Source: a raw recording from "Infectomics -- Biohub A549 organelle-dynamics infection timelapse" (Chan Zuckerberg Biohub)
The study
Live human lung adenocarcinoma cells (A549) carrying a fluorescent organelle reporter are filmed in 3D on a label-free and light-sheet microscope, uninfected or infected with Zika or dengue virus, to follow organelles during infection. With this marker, uninfected and dengue fields are listed, 12 each.

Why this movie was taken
It is one field of many from a systematic collection, not chosen for an event. Dengue virus, MOI 5, well B4. Top: fluorescence, green = TOMM20 (mitochondria), magenta = mCherry viral infection sensor. From general knowledge, not the record, such sensors are anchored in the endoplasmic reticulum and enter the nucleus once cut by the viral protease. Bottom: label-free phase, same field, one plane. 32 frames, 24.9 min apart, from 5 h to 17.88 h after infection (taking the archive's time as the first frame); 0.168 µm per pixel. Fluorescence is a projection that may not span the whole cell depth, shown with gamma 0.7; the brightest parts can saturate. Contrast is fixed; bleaching, drift and focus are uncorrected. One empty end frame was cut. Fields of one well may overlap.

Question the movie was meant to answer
Do the sensor's distribution and brightness, the mitochondria and the cells' shape change over these hours, in which cells and when, and how do they compare with uninfected fields?

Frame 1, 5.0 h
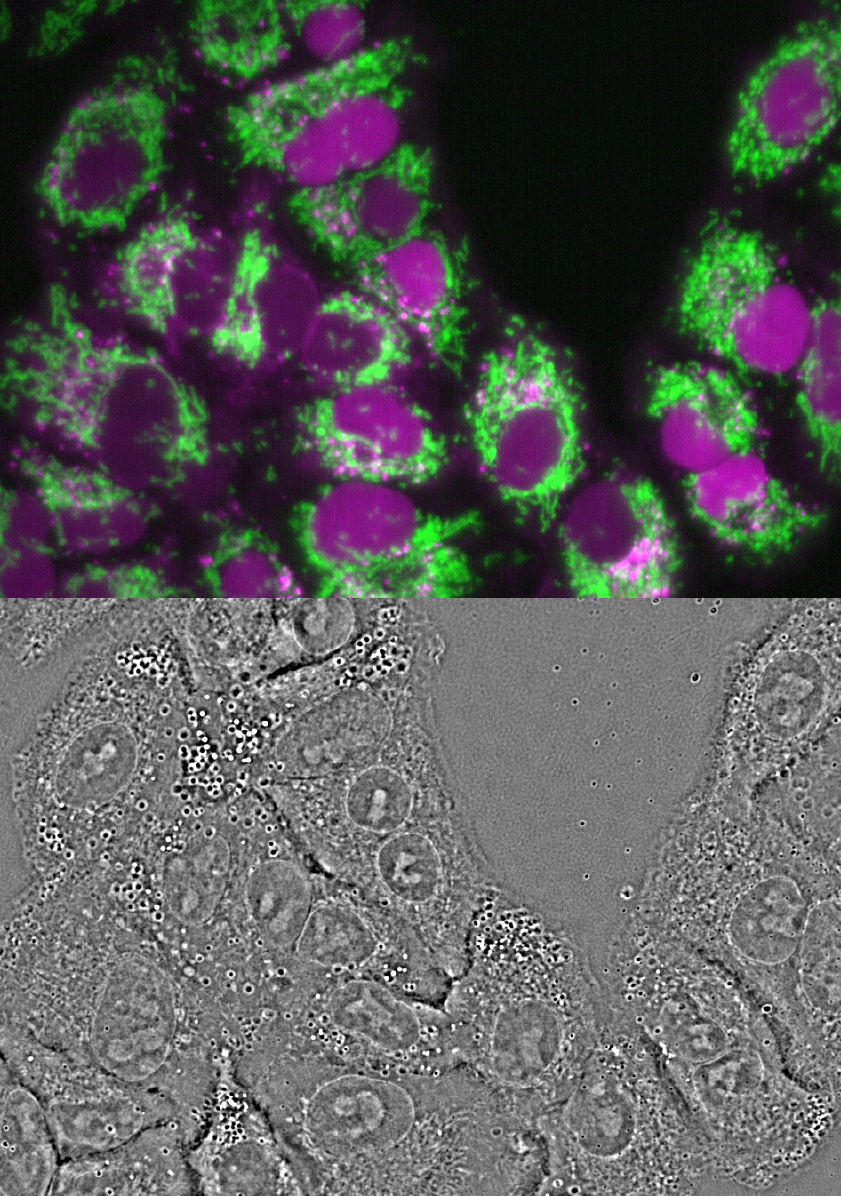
These A549 cells form a flat epithelial island with open edges, and each has a TOMM20-labelled mitochondrial network packed around its nucleus. TOMM20 sits in the outer mitochondrial membrane as part of the import machinery, so it reports the network's shape and position, not its respiration. Dengue virus enters by endocytosis and translates its genome at the ER, where its NS2B-NS3 protease is made. If the mCherry sensor works as such sensors usually do, that protease frees it from the ER to enter the nucleus, and the movie asks when this happens and whether mitochondria and cell shape follow.

At 5 h the cells look healthy: they are well spread, with smooth nuclear outlines, clear nucleoli, and mitochondria in threads and short rods. Clusters of refractile granules, probably lipid droplets or vesicles, sit in several cells. The sensor shows two states. At least four interior cells hold it as a cytoplasmic haze with a thin rim around a nucleus no brighter than its surroundings, as expected of uncut sensor in the ER and nuclear envelope; uninfected cells with this sensor look the same. Most others, especially around the gap, already have filled nuclei and little haze, so cleavage has probably begun. That is early: with a similar reporter in another cell line, translocation began about 8 h after infection (PMC9640912). Filled nuclei differ severalfold, so sensor expression or protease level probably varies too. Bright puncta beside many nuclei may be lysosomes holding acid-resistant mCherry.

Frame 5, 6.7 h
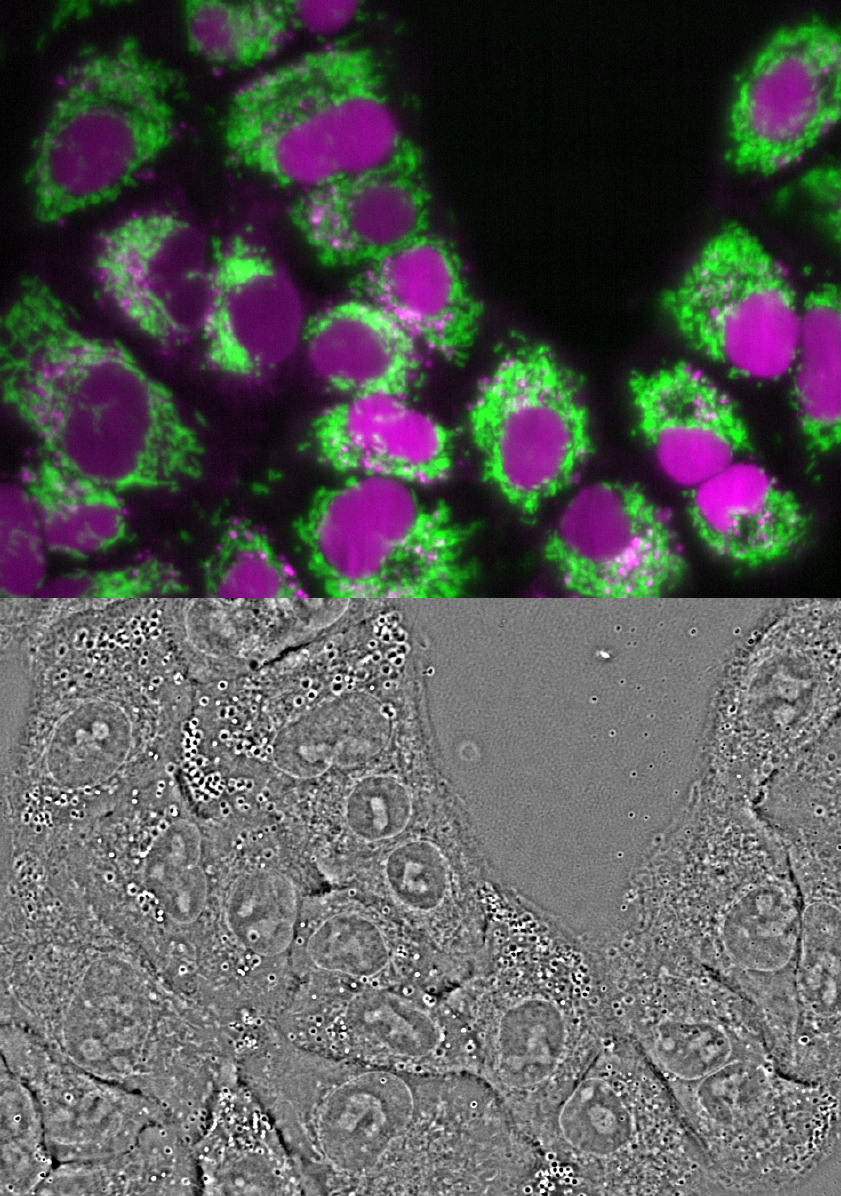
Over these 100 minutes the sensor is already moving from ER to nucleus in many cells, while the epithelium otherwise carries on. The smallest of the rimmed interior nuclei turns from level with its cytoplasm to clearly brighter, rising about 1.6-fold, and the nucleus of the cell below the gap tip nearly doubles. Several nuclei that were already filled gain about half as much again. Over the same time the diffuse mCherry between the interior nuclei falls by about 40%. Brighter nuclei with a fading cytoplasm fit protease cleavage and nuclear import; more synthesis, nuclear rounding or a focus shift would not easily change the two in opposite directions. The left-most interior nucleus stays empty and rimmed, so neighbours are not in step. The perinuclear mCherry puncta persist and move about, as lysosomes or other vesicles would.

Mitochondria keep remodelling. In one interior cell the network opens from a narrow band beside the nucleus into a crescent around it, probably as nucleus and organelles shift together. Several networks look shorter and more compact at 6.7 h, but long threads were still clear in the large cell at 6.2 h, so I would not call this fragmentation. Cells stay spread with intact nucleoli, and I see no rounding or death.

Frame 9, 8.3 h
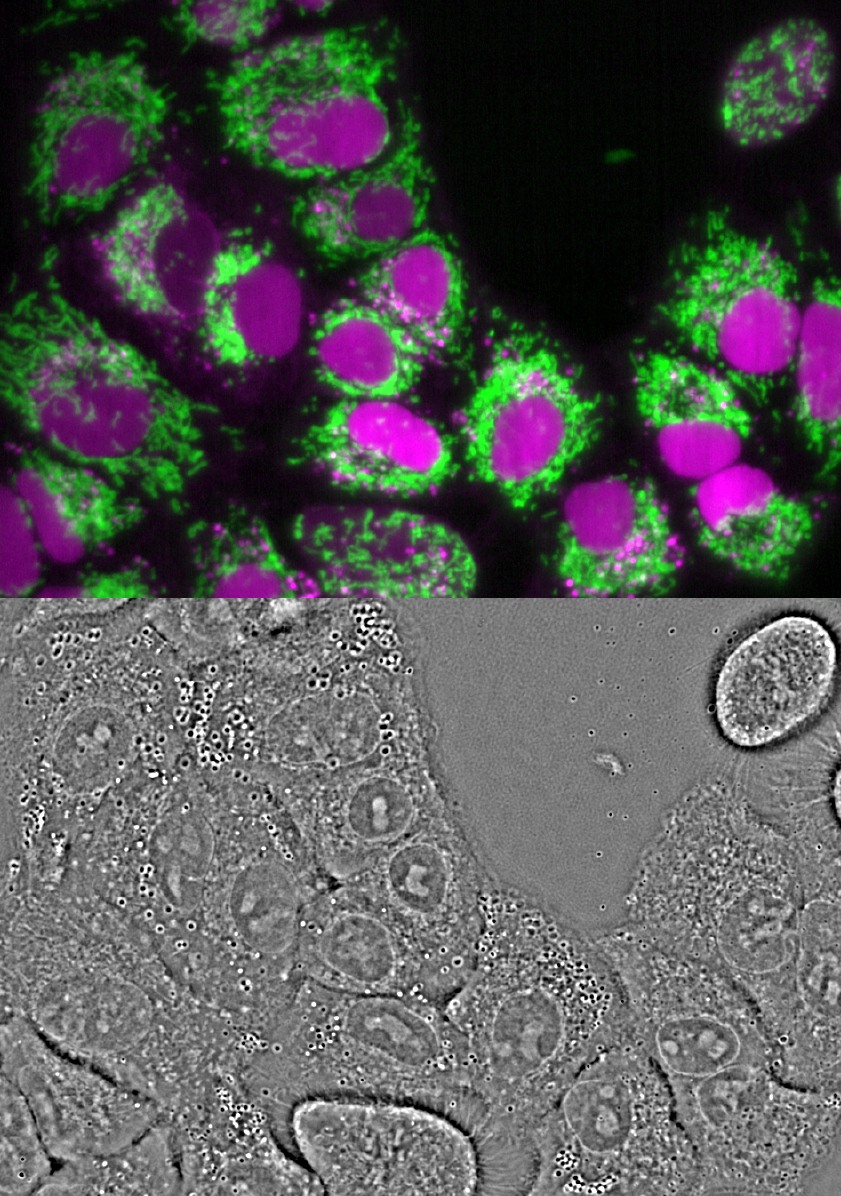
Two cells have probably entered mitosis: within one 25-minute step, the bottom-edge cell and the isolated one across the gap round up into smooth, refractile ovals. Both had filled nuclei at 7.9 h. Now mCherry is dim throughout the cell and no nuclear outline or nucleoli remain, as expected if nuclear envelope breakdown released the freed reporter. Their mitochondria are scattered short pieces, as in other dividing cells. Fine retraction fibres still tether the bottom cell, and neither blebs, so death is less likely, though only division would settle it. This loss of nuclear mCherry therefore should not be read as the sensor switching off, nor this fragmentation as viral damage.

Elsewhere sensor translocation spreads. Since 6.7 h the two right-hand interior nuclei that were rimmed at 5 h have brightened about 1.6- to 1.7-fold, and the nucleus of the granule-rich cell at the gap tip, the one below it and that of the large spread cell about 1.5-fold, as the interior cytoplasmic haze keeps fading. Protease cleavage explains this better than a general gain in reporter. The left-most interior cell still has a dark, rimmed nucleus. The large spread cell shows long mitochondrial threads again, so the compaction at 6.7 h was not lasting fragmentation there.

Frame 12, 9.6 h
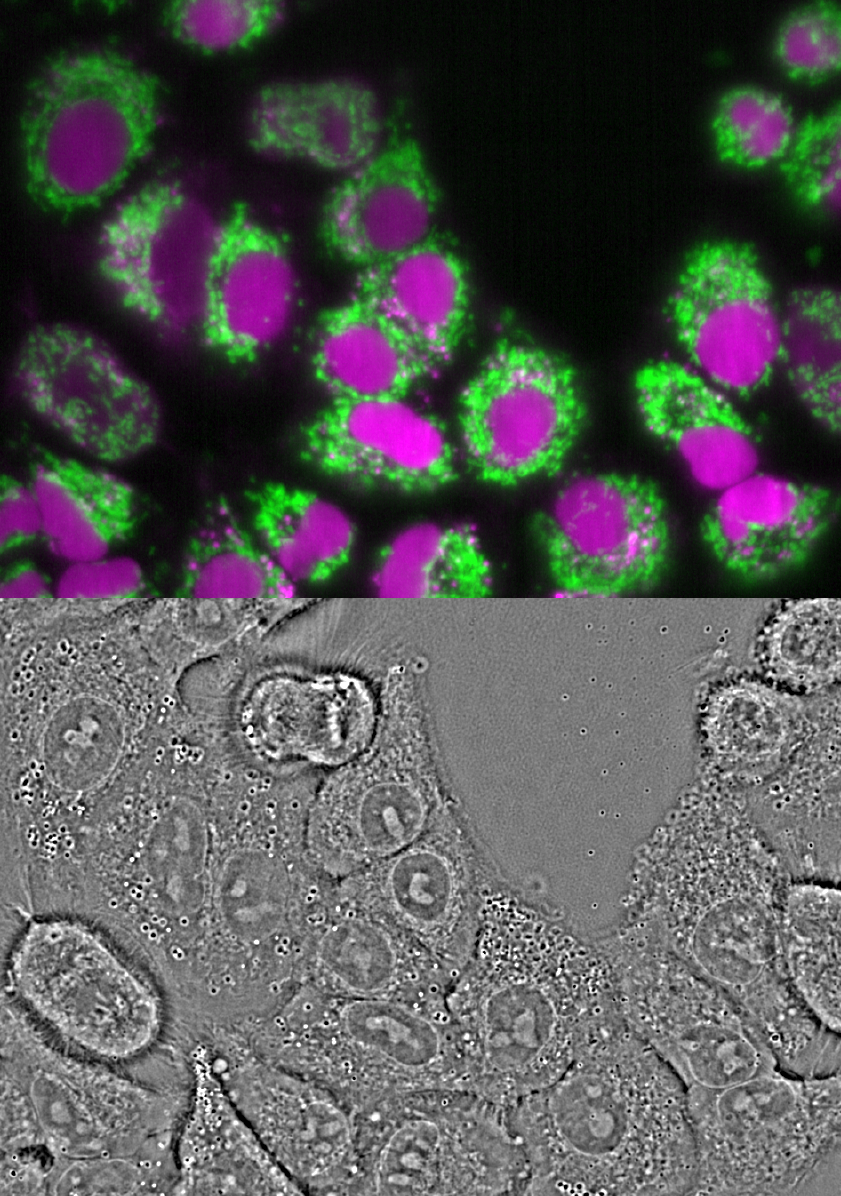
The two rounded cells do complete division, confirming the mitotic reading. The isolated one has become two daughters by 8.7 h, when the bottom cell is pinching in two with blebs at its surface. mCherry refills the bottom daughters' nuclei by 9.2 h, and they are respreading by 9.6 h. As the envelopes re-form, nuclear import probably re-concentrates reporter that was already soluble, so this rapid brightening need not mean new protease cleavage. In uninfected fields, daughters of dividing cells keep dark nuclei, so refilling is not a product of mitosis alone.

Three more cells follow. The granule-rich cell by the open edge and the large spread cell both lose nuclear mCherry by 9.2 h; the large cell is still flat with long mitochondrial threads, so reporter release precedes its full rounding. By 9.6 h it is an oval with retraction fibres, the granule-rich cell is furrowing, and a cell at the right edge has rounded. The monolayer is still cycling actively. Among non-dividing cells, the middle interior nucleus gains about another third, while most nuclei around the gap level off and the left-most interior one is only starting to rise. Mitochondria look blurrier everywhere at 9.6 h, suggesting focus rather than fragmentation.

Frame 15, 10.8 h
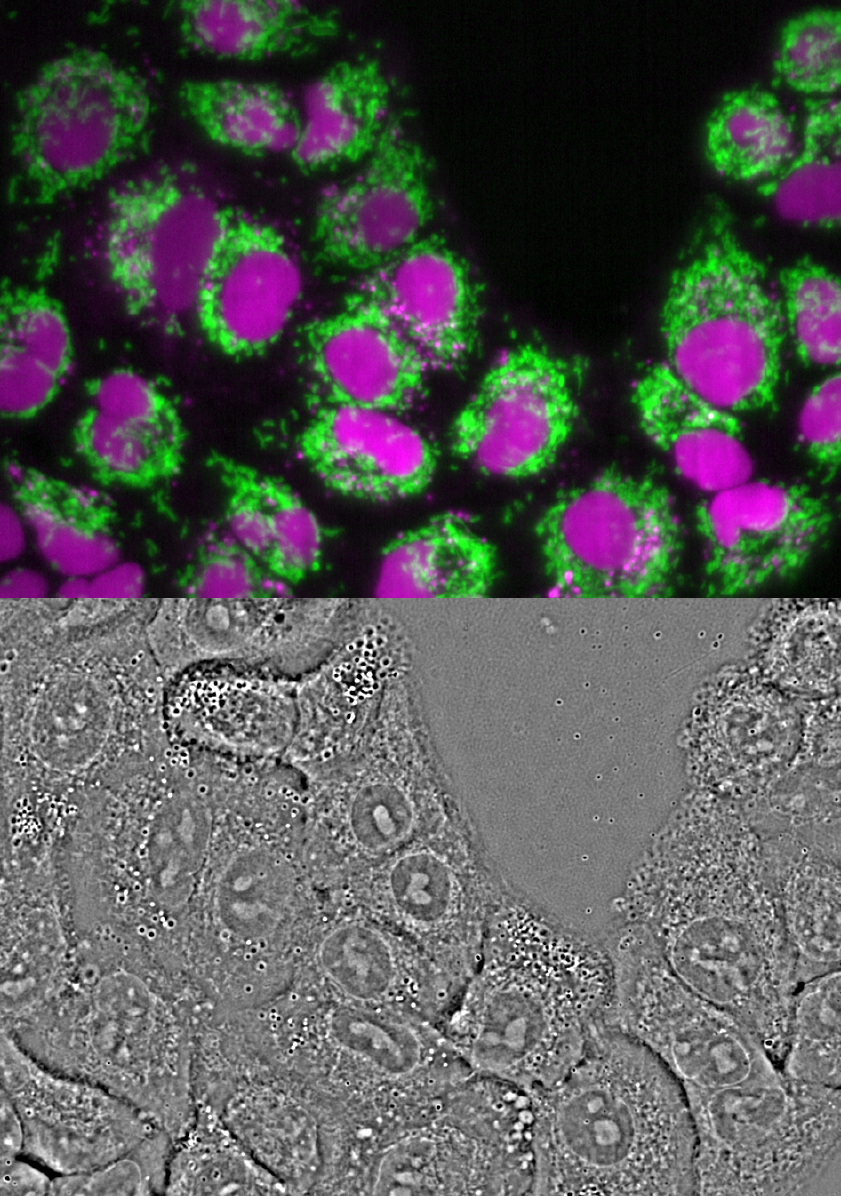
The three dividing cells finish mitosis and return to interphase, so infection at this multiplicity has not stopped division here. The granule-rich cell has two daughters with refilled nuclei by 10.0 h, joined at a narrow contact; the one beside the gap flattens first while its sister stays rounded. The large oval is replaced by a respreading daughter with a small two-lobed nucleus; the cell beside it at the field edge is probably its sister, although its nucleus is larger and it could have moved in. The right-edge cell still has dim mCherry at 10.0 h and is followed by two filled nuclei at 10.4 h.

Daughter mitochondria quickly rebuild a perinuclear network, with strands lying over or in grooves of the new nuclei. Threads look crisp again by 10.8 h, supporting focus as the cause of the earlier blur. The left-most interior cell, the last with an empty, rimmed nucleus, now begins to translocate its sensor: its nucleus brightens by about half while remaining much paler than its neighbours, whose nuclei are nearing a plateau. It lags the adjacent cells by hours, probably through later infection or slower protease build-up. The upper-left nucleus dims slightly, perhaps through focus or bleaching.

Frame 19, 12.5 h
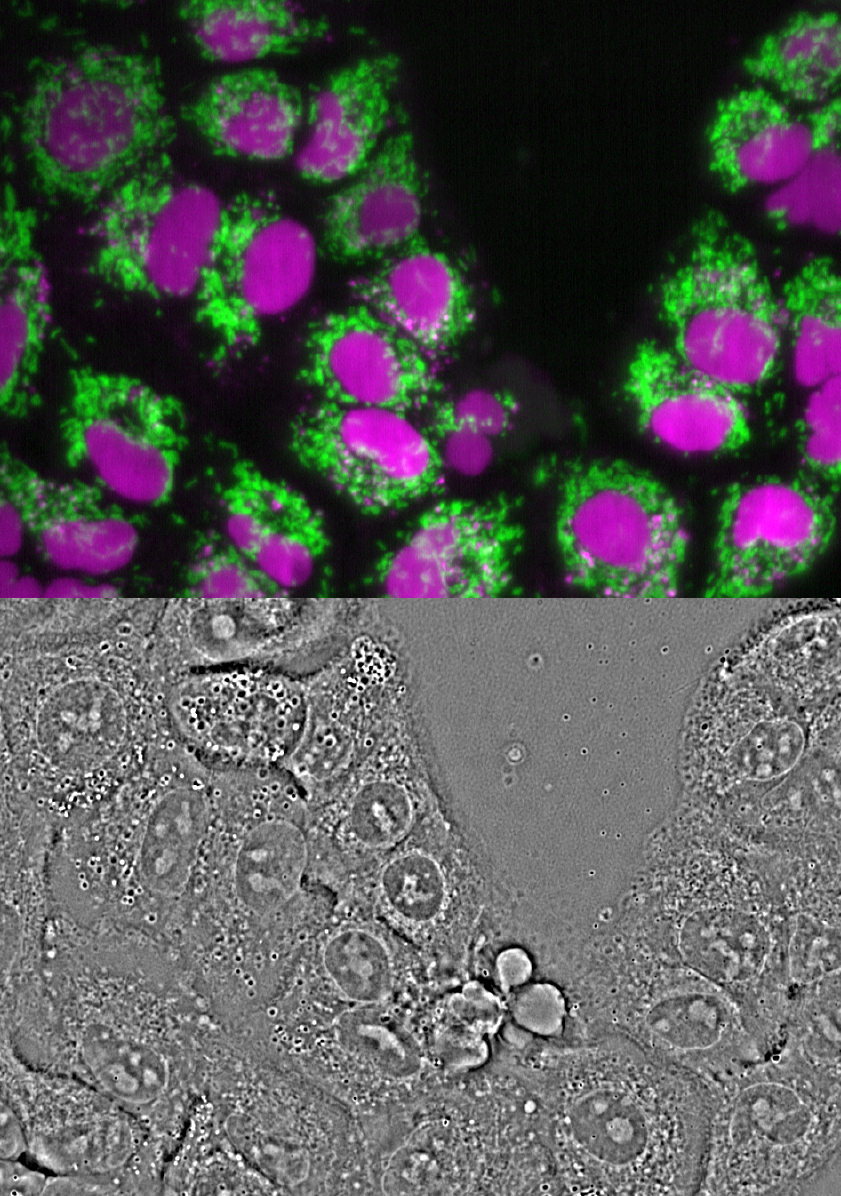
One cell at the tip of the open gap dies, the first death seen here. At 12.1 h it is still spread, with an intact nucleus inside a dense mitochondrial ring. By 12.5 h it has collapsed into fragments with large smooth blebs, leaving two dim, rounded mCherry bodies and a few scraps of TOMM20-labelled mitochondria. Breakup within 25 minutes suits apoptosis, in which caspases dismantle the cytoskeleton and nucleus, and the two bodies may be nuclear pieces. The swollen, pale blebs and heavy signal loss could instead mean membrane rupture. An aborted mitosis is less likely, since no rounding was caught beforehand.

Dengue could have triggered this. The cell's nuclear mCherry had more than doubled between 5 and 8.3 h and then held steady, as expected of an infected cell, but neighbours with the same history survive with full networks and nucleoli. Translocation therefore does not by itself foretell death. Meanwhile the left-most interior nucleus, the last to fill, brightens by about another half to 12.5 h, its rim is lost and its cytoplasmic haze thins. Mitochondria cross more nuclei at 12.5 h, perhaps through a focus shift.

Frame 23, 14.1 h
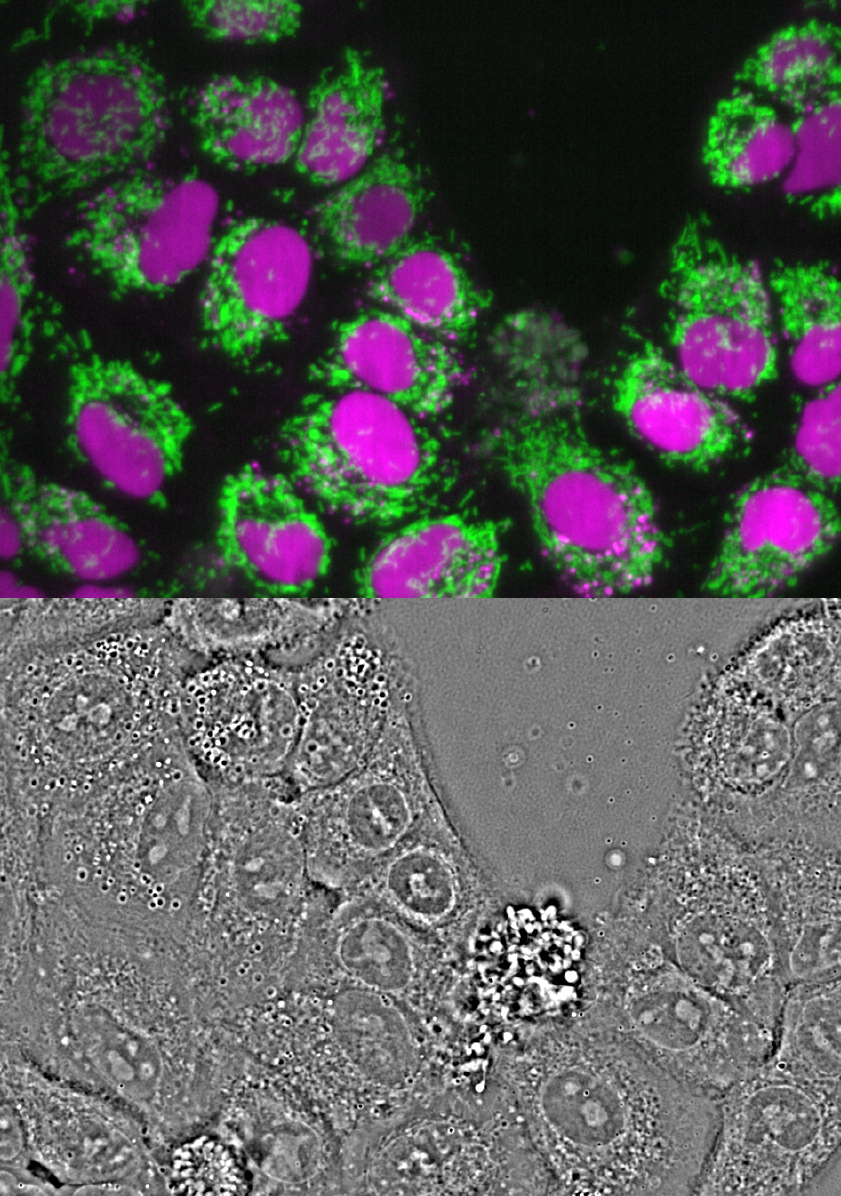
The dead cell at the gap tip is breaking down, and a second cell has died at the bottom edge. By 12.9 h the first cell's large blebs have mostly given way to a cluster of small refractile bodies, which favours apoptosis. Its mCherry bodies have mostly faded, with dim pieces left at 13.3 h, while TOMM20 remnants outlast them. Soluble reporter probably leaks through failing membranes before membrane-anchored TOMM20 is lost.

The second cell, which was rich in granules, still had a moderately filled nucleus and mitochondria at 12.9 h, then collapsed into a similar cluster by 13.3 h. Both dead cells had filled nuclei, so both had probably met the viral protease, but so had most survivors; dengue is a plausible cause, not a proven one.

Neighbours respond locally: the cell below the gap tip stretches its mitochondrial network toward the corpse, perhaps spreading into vacated space, and the bent nucleus beside the second death fills out. Its surviving neighbours keep threaded mitochondria. The last interior nucleus to fill reaches a plateau by about 13.3 h. The lower nucleus of the pair near the gap brightens by about a fifth as it changes shape, so further cleavage there is possible but not established.

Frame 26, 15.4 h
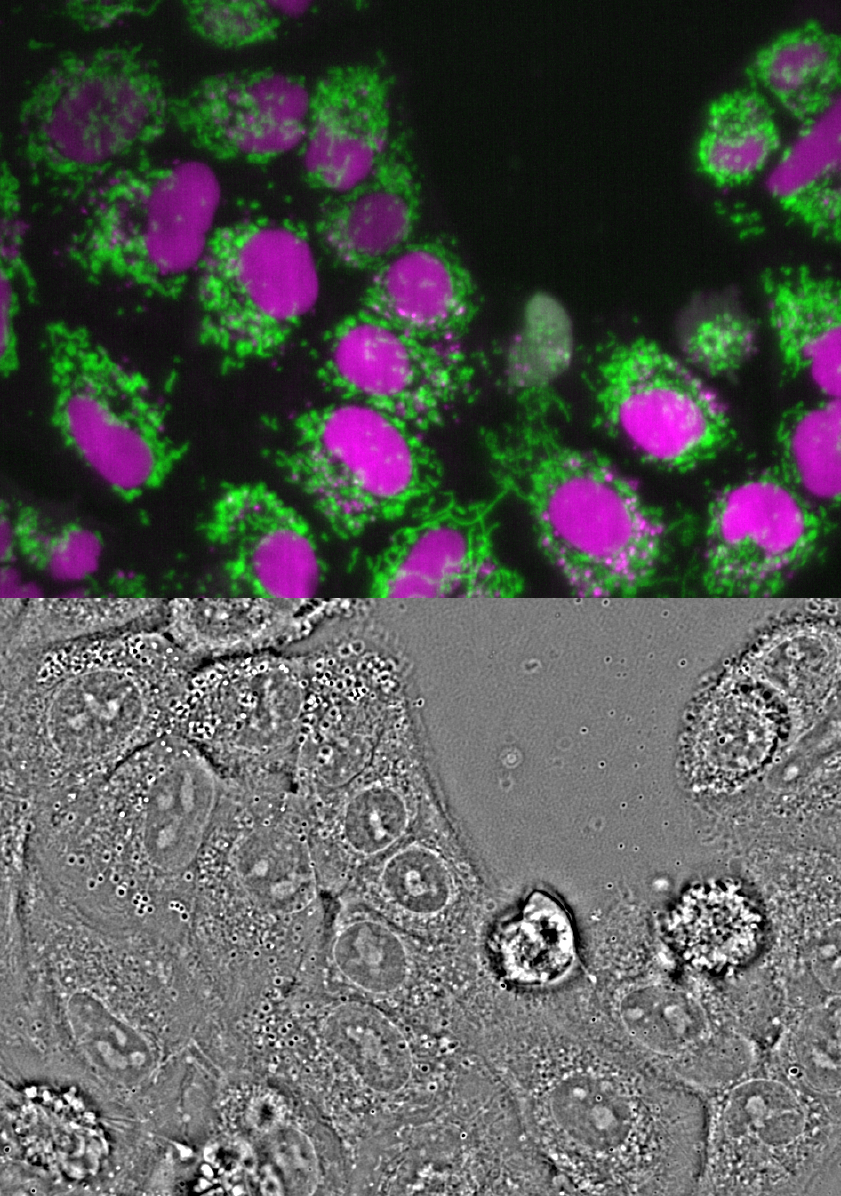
Two more cells die, bringing the total to four since 12.5 h, so loss is becoming a sustained pattern. The cell right of the gap tip was spread, with long mitochondrial threads, at 14.1 h. By 14.6 h it is a blebbing cluster with a shrunken but still mCherry-filled nucleus and clumped, punctate mitochondria. The nuclear signal is gone by 15.0 h while TOMM20 puncta persist, supporting loss of soluble reporter before membrane-anchored TOMM20. The cell near the lower-left corner collapses similarly by 15.4 h, its small nucleus still filled. Shrinkage with blebbing fits apoptosis, and mitochondrial fragmentation accompanies collapse rather than visibly preceding it.

Both had filled nuclei, though not unusually bright ones. No comparable collapse appears over these hours in four uninfected fields from another well, which were imaged alike, so light exposure alone is an unlikely cause and infection the likelier one; differences between wells remain possible.

The first corpse compacts into a rounded remnant with diffuse signal, possibly autofluorescence. The cell below extends a mitochondrial network beneath it, and the bottom-edge neighbour shows long, branched threads, so survivors remain dynamic. The granule-rimmed cell right of the gap becomes more compact.

